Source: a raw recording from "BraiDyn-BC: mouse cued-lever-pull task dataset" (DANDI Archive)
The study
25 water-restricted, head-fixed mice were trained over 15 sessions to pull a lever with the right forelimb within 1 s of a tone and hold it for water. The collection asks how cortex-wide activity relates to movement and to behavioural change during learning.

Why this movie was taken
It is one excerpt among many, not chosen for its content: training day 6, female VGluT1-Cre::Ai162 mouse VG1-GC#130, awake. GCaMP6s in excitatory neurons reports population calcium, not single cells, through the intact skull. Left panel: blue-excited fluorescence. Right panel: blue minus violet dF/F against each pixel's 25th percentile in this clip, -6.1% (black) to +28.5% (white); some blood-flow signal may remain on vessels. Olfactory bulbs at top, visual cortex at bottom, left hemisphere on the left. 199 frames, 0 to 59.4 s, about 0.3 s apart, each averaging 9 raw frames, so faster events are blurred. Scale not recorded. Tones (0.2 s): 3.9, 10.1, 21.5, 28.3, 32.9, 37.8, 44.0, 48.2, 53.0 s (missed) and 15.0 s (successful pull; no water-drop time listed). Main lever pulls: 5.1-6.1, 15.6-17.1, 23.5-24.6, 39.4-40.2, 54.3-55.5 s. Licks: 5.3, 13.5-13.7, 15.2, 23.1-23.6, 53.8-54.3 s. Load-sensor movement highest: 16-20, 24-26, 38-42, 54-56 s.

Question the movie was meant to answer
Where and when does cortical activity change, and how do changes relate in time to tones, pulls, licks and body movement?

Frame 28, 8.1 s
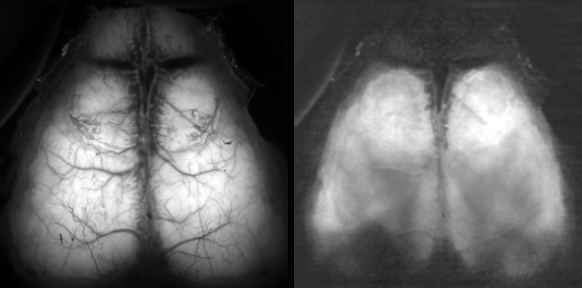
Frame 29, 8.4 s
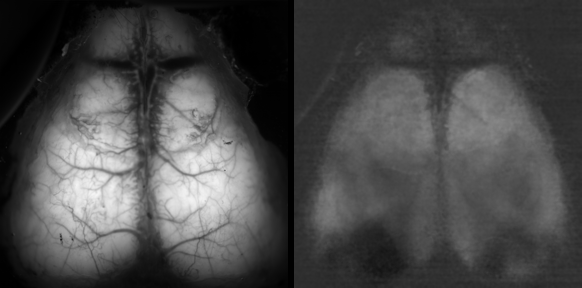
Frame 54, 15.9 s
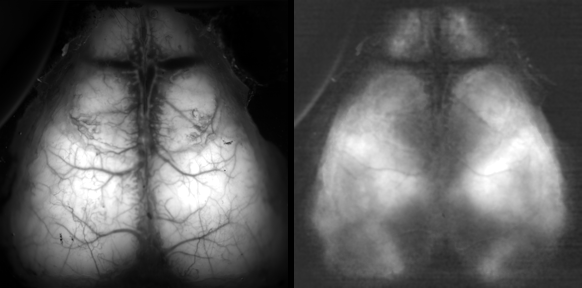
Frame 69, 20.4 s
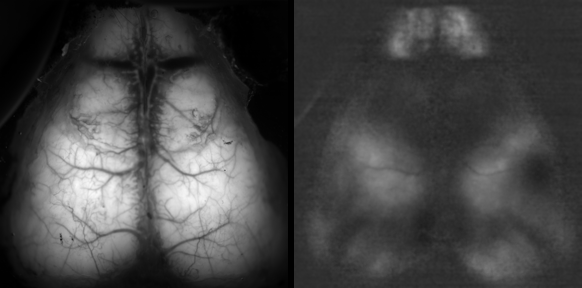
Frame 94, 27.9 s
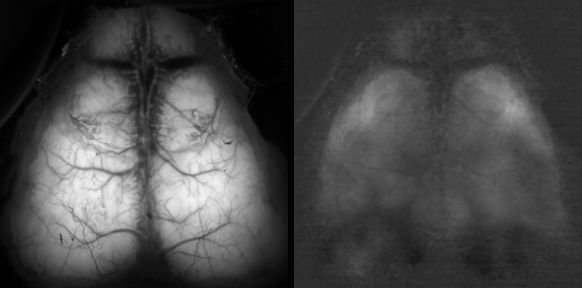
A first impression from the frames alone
Brief bilateral frontal bursts come in at least three spatial types. Seen: frontal cortex jumps to about 13-28% and mostly collapses within 0.3-0.6 s. At 32.1 and 42.3 s only frontal cortex and a lateral orofacial-whisker strip take part. At 30.6 and 37.2 s retrosplenial and visual cortex join while central somatosensory cortex is spared. At 8.1, 46.5 and 51.3 s somatosensory cortex joins too. Established: some GCaMP6 lines show interictal-like events, and brief orofacial movements drive frontal cortex. Inference: a single stereotyped discharge should recruit the same areas each time, so varied partners fit several movements or several network routes better, although epileptiform events can also vary. The cause is open.

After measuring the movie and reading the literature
Brief frontal cortex flashes in a still mouse
In one minute of recording, the front of both halves of a mouse's brain flashed briefly nine times while little body movement was registered, with varying other areas joining in, but the flashes do not sort reliably into three kinds and their cause is untested.

First, what could not be tested: the cause. No electrical recording, face video, pupil or 30 Hz frames were available, and the clip is one selected minute.

Seen: frontal cortex of both hemispheres produced nine brief bursts, each with prominence 12-28% and half-height width 0.4-0.8 s. They are in the uncorrected blue fluorescence and the background is flat, so subtraction or lighting did not create them. There is no depth projection. Averaging nine raw frames can, however, blunt and widen events, hide order between areas, and make one spreading event look like different maps. The 25th-percentile baseline and display range affect amplitudes, and the display clips at 28.5%.

Seen: partner areas vary. At 32.1 and 42.3 s almost only the lateral strip joins; at 30.6 s visual and retrosplenial cortex exceed frontal; at 8.1, 46.5 and 51.3 s somatosensory cortex joins. Not established: three types. Under six baselines, three clusters never beat a single-cloud null (p 0.17-0.78), and 37.2 s always resembled 42.3 s more than 30.6 s, the partner the reader gave it. Nine bursts give little power, so a true set of types is not excluded.

Nine of nine bursts lie in low-load bins, and none within 2.5 s of a detected lick. Three lie 2.0-2.2 s from a pull. Eight lie in one 21 s stretch in which 84% of all time is low-load, so the link to stillness is weak. Olfactory-bulb signal is below median in seven of nine, not all. The absence of bursts for 2.2 s after tones was noticed after the fact.

Sharp frontal bursts occur in 3 of 5 other movies, from two mice including this one. In mouse #127 five of six come just before licks; in this mouse's day 4 the one burst coincides with a tone and lick. None occur in an awake third mouse or an anaesthetised fourth. Sharp bursts can therefore accompany ordinary behaviour, which speaks for unseen face movement in the main clip.

I lean to bursts of quiet or drowsy wakefulness (about 40%), over covert movement (30%) and interictal-like events (25%), without a decisive result. Variable partners do not exclude epileptiform discharge, since the nearest known paper, PMC5604087, describes occasional posterior involvement. The source paper says such activity was absent; these bursts resemble the published description but do not prove it wrong. What is left as new is small: one clip with variable-partner bursts that merit checking in the 30 Hz data and face video.

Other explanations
1. Epileptiform (interictal-like) events of a GCaMP line, about 25%. For: >10% dF/F, brief, bilateral, mainly anterior-lateral, 8 in about 21 s with shortest gap 1.2 s, as described in PMC5604087, which also allows occasional retrosplenial/visual involvement. Eight of nine have prominence >=16.6%, separated from 11.9%. Against: variable maps; that gap is no larger than the one below it (7.6 to 11.9), so there is no clear separate cluster at 3.3 Hz; 1 per minute on days 4 and 9; the source authors report none. Missing test: LFP and 30 Hz prominence-width plot.

2. Covert face, whisker or postural movement, about 30%. For: frontal plus lateral strip in 32.1 and 42.3 s; in mouse #127 5 of 6 similar bursts precede licks (circular-shift p = 0.025, though licks fill most of that clip and those bursts also have low load, p = 0.015; one coincides with a tone), and 1 of 1 on day 4 coincides with tone and lick. Against: 0 of 9 within 2.5 s of a detected lick and 0 of 9 within 2.0 s of a pull here; frontal signal reached only 7.6-15% near the 5 detected lick bouts. Spout and load sensor cannot see small face movements. Missing test: face video.

3. Blood flow, motion, lighting or frame artefact, <3%.
4. Direct tone response, <2%: all nine are 2.3-4.5 s after the last tone.
5. Timing or expectation of the next tone, about 2%: 9 of 9 fall in a window covering 39% of the clip (p = 0.015, window chosen after seeing the data).

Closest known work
Nearest: PMC5604087 (opened), Steinmetz 2017. Same: large, brief, bilateral, mainly antero-lateral events, no obvious behaviour, occasionally visual/retrosplenial, 0.1-0.5 Hz. Different: LFP-supported, mostly Emx1-Cre;Ai93; Slc17a7-Cre;Ai95 0/7; Ai162 not in its incidence table. 
PMC9722264 (opened by passage): Ai162 with Emx1-Cre, variable slow waves under sedation, no epileptiform activity seen; cites slow-wave-like activity in awake rest. 
PMC7758068 (opened by passage): only about 50% of 10-15 s rests in head-fixed mice were fully awake; no calcium bursts. 
PMC8285666 (abstract only): task-evoked orofacial cortex activity. 
PMC12307678 (source; opened): says aberrant activity absent. 
Left as new: only that one clip of one VGluT1-Cre;Ai162 mouse has such bursts with variable partners, cause unknown.

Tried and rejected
Three-type clustering: not supported under six baselines. Artefact checks: bursts survive. Tone-locked response: rejected. Stillness inside the 28-53 s stretch: uninformative, 84% base rate. My earlier statement that no pull lies within 2.5 s was wrong: three bursts lie 2.0-2.2 s from a pull. My earlier r = -0.45 for 37.2 versus 30.6 s depends on baseline; only its ranking below 42.3 s is stable. Spike-wave and motif searches gave no closer match.

